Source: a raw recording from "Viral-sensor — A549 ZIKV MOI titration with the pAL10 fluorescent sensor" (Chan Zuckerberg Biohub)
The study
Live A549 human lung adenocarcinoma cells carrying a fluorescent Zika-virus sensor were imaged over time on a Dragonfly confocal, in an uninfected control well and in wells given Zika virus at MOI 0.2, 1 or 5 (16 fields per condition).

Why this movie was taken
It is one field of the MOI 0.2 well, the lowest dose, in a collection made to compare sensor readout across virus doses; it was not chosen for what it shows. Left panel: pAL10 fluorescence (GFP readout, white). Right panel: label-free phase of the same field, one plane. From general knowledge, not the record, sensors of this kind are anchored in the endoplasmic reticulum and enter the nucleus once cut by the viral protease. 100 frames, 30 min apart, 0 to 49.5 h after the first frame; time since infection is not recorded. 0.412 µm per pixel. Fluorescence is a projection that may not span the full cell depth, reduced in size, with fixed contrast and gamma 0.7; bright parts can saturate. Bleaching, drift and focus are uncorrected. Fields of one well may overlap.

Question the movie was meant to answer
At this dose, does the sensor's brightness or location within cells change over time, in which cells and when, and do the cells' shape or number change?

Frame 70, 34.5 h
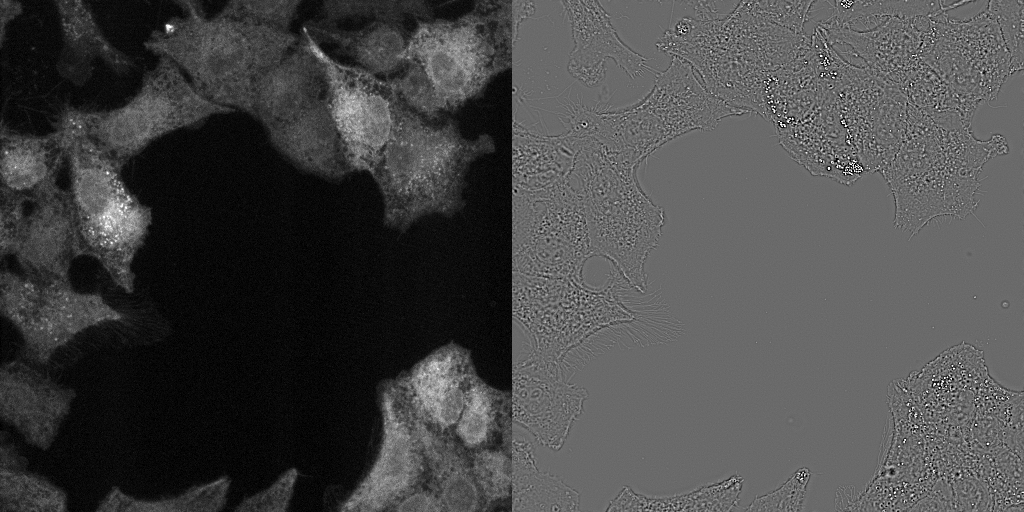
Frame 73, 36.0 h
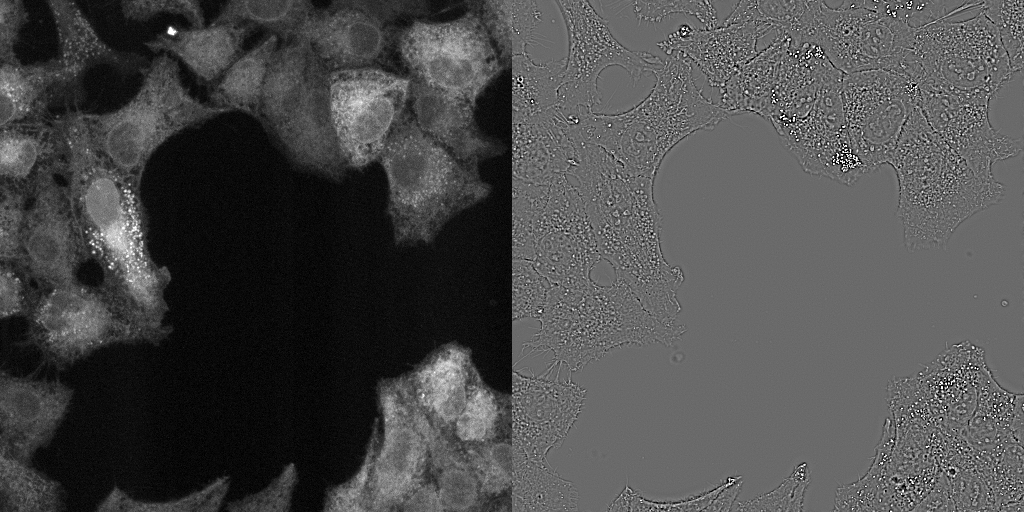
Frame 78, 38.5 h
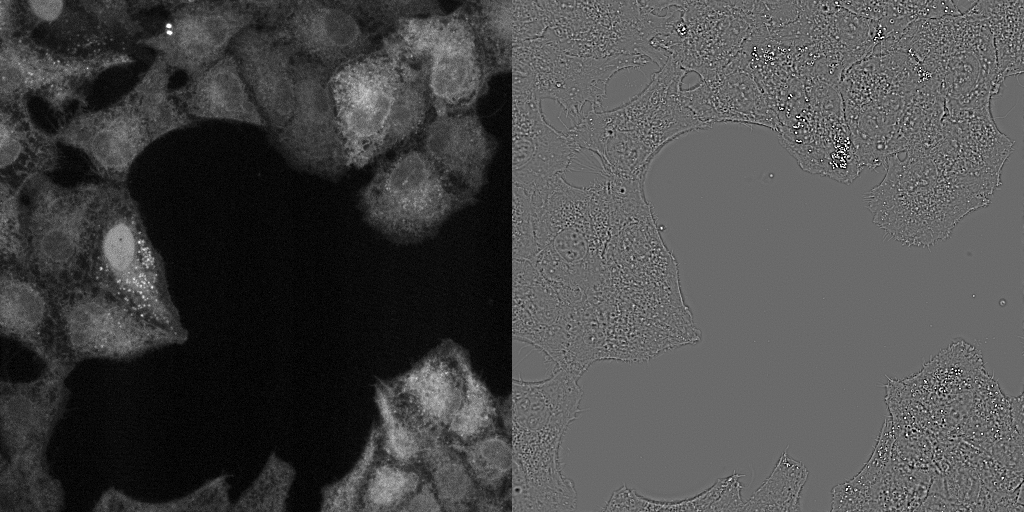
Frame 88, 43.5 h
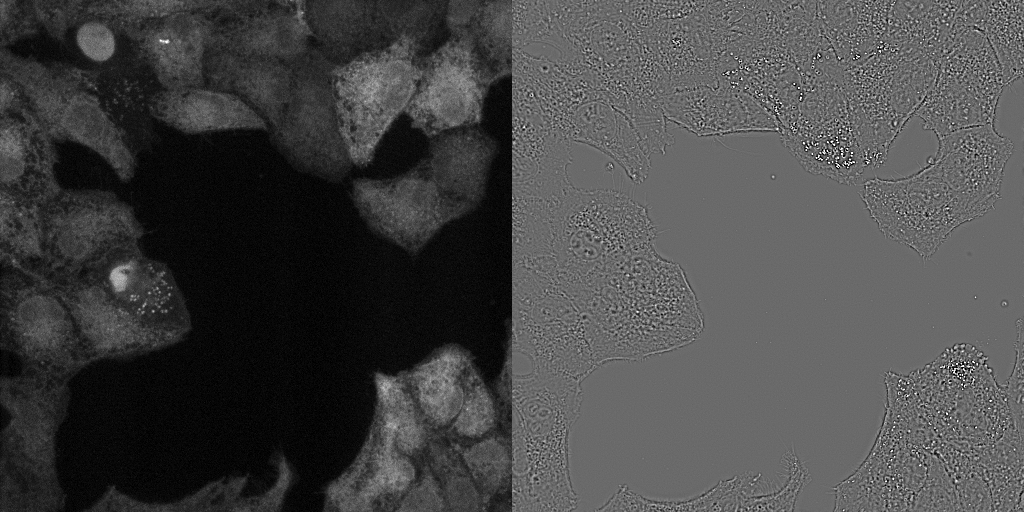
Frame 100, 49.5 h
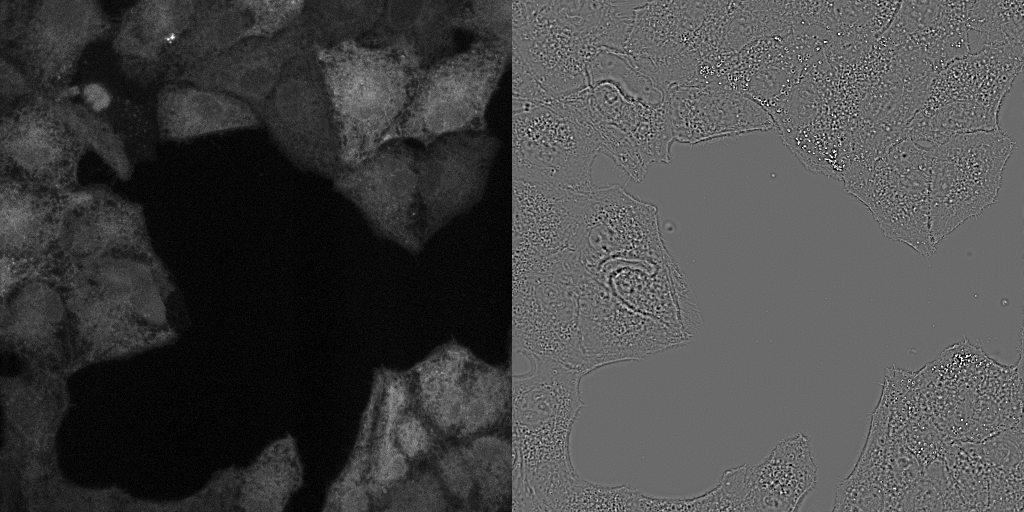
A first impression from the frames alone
The GFP-filled nucleus contracts slowly over about 10 h around a persistent dark spot. Frames: the smooth oval of 38.5 h becomes smaller, brighter and angular. Earlier notes measured roughly 210 to 125 µm² between 39.0 and 42.0 h and about 85 µm² late. A dark spot, small at 38.0-38.5 h, is more prominent at 41.0-42.0 h and still visible at 48.0 h. Knowledge: apoptotic condensation usually finishes much faster. Inference: slow volume loss, compression by a perinuclear compartment or early chromatin condensation could each explain it. The spot may be a nucleolus or an invagination. Contraction begins right after conversion and hours before the clear pocket is visible, which weakens simple pushing by that pocket.

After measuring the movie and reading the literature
Sensor-positive nucleus loses half its outline area
In one cell whose Zika sensor had switched on, the outline of the glowing nucleus fell to less than half its area, mostly within about two hours; roughly a quarter of the sensor-positive nuclei that could be followed also lost outline area, but without depth images nobody can say how much is real shrinkage and how much is the nucleus rounding up or moving out of the imaged layer.

What cannot be tested comes first: these films hold no depth stack, DNA, lamin or death marker, so nuclear volume, infection status of each cell and cause of death are unknown. Everything below is outline area and appearance.

One granular cell in the lowest-dose field filled its nucleus with GFP at about 36-38 h, the expected protease readout (general knowledge). The first reader saw this nucleus contract slowly over 10 h around a dark spot. The outline does contract, but two thirds of the loss takes two hours. Fluorescence alternates in focus between odd and even frames; on odd frames only, area goes from 207 µm² at 39.0 h to 130 at 41.0 h and 93 at 49.0 h, at two thresholds and without saturation. Brightness rises less than area falls, so I infer that rounding in depth explains a good part. From 41.5 h even frames show the dark spot opening to the edge as a notch, more like a fold than a nucleolus.

Is it general? I ran one filter over all five movies. Of 24 GFP-filled nuclei, 8 lost over a quarter of their area; two of those tracks start on a whole or rounded cell, leaving 6 of 22. Sixteen kept at least 90%. The uninfected movie had none to measure. So conversion alone does not shrink a nucleus, and shrinkage is a minority outcome within the time followed, with the caution that stable tracks are often shorter.

By unblinded eye a clear pocket lay beside 3 of the 6 shrinking nuclei and none of the 16 stable ones. That association is suggestive, but the order is not consistent: shrinkage came first in the main cell, at about the same time in the second cell of that field, and after the vacuoles in the cell from another field. That last cell's area also swings between 72 and 143 µm², partly from focus. I therefore make no claim that shrinkage starts vacuolation or the reverse.

Could projection have made it? Partly, yes. Focus alone changes area up to twofold, and at 49.5 h the bright nucleus vanishes while its surroundings brighten, which could be rupture or a plane jump. A pure focus effect is less likely, because the trend holds within same-parity frames while most other nuclei measured the same way stay stable.

Best reading: late change in a Zika-sensor-positive cell, with a rounding, indented nucleus and uncertain volume loss. The nearest paper opened tracks A549 cells from nuclear GFP to death with a similar reporter (PMC5850402); vacuolating death with Zika is also known. What is left is a per-cell time course of nuclear outline, new only in detail.

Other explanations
1) Purely optical (plane drift, rotation, nucleus leaving the imaged depth): about 20%. For: odd/even frames differ up to twofold, other2 fluctuates 72-143 µm², the projection may not span the cell, and the nucleus vanishes at f100. Against: the trend holds within same-parity frames at two thresholds with rising brightness, and 16 of 24 nuclei measured the same way keep their area.
2) Early apoptotic condensation: about 10%. For: smaller, brighter, angular; Zika causes caspase-3 cleavage in A549 (PMC5850402). Against: no fragmentation in about 10 h; GFP does not mark chromatin. No caspase test possible.
3) Compression by the clear pocket: about 7%. For: other2 vacuoles precede the drop and cell B is near-simultaneous. Against: cell A loses two thirds of its area before the pocket is visible, and 3 of 6 shrinking nuclei have no clear pocket. An unseen perinuclear compartment is not excluded.
4) General result of conversion or bleaching: under 5%; 16 of 24 converted nuclei do not shrink.

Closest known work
NEAREST: PMC5850402 (opened, passages): A549 cells with a Zika protease-cut nuclear-GFP reporter, live imaged; over 50% die within 16 h after nuclear GFP, death called from DIC shape. Same: cell line, virus, reporter principle, delay to death. Left as new: only a per-cell time course of nuclear outline area and notch; the passages read give none.
PMC6971992 (opened, passages): review citing Monel et al. 2017 for ER-derived vacuoles and paraptosis-like death with Zika. Same: large vacuoles. Differs: no nuclear area in passages read. Monel (PMC5470047) could not be opened.
PMC7508361 (opened, passages): Zika-infected myoblasts, TUNEL-negative, nuclear alterations and strong vacuolization in EM. Differs: fixed, other cell type.
PMC8310316 (opened, passages): live chromatin condensation before membrane permeabilization in plaques. Differs: DNA dye, not Zika.
PMC10754076 (opened, passages): Zika perinuclear replication compartments of 50-300 µm²; candidate for indentation; no nuclear shrinkage in passages read.
PMC6249643 (opened, passages): label-free imaging of other viruses; whole-cell volume, not nuclear area.
PMC13517270, PMC5583673 (opened; no match for words sought). PMC13288479 (not opened; search result): Zika replication vesicles cluster on one side of the A549 nucleus.

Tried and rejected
First segmentation mixed odd and even frames and gave alternating areas; only same-parity frames are compared now. Its f74-76 contours missed the nucleus; a check f76-78 spot sizes include granular cytoplasm. In a check the filter starts cell A only at f80 and takes medians of three frames, so it scores 135 to 92 (ratio 0.68), milder than 207 to 93; cell B 203 to 128 (0.63) against 201 to 114 in a check. Tracks #4 and #20 rejected as nuclear shrinkage because they start on a whole or rounded cell, although #20 still falls 119 to 78 after rounding. Track #9 rises 106 to 155. Several short tracks and edge-touching crops weaken the count; some other9/other4 nuclei are saturated, so only their area is used. Neighbouring unconverted nuclei could not be segmented; by eye they do not visibly shrink, so the proposed refutation test on neighbours is unrun. Pocket scoring was by unblinded eye. My earlier wording that shrinkage comes 'as the pocket forms' in all three cells is withdrawn.

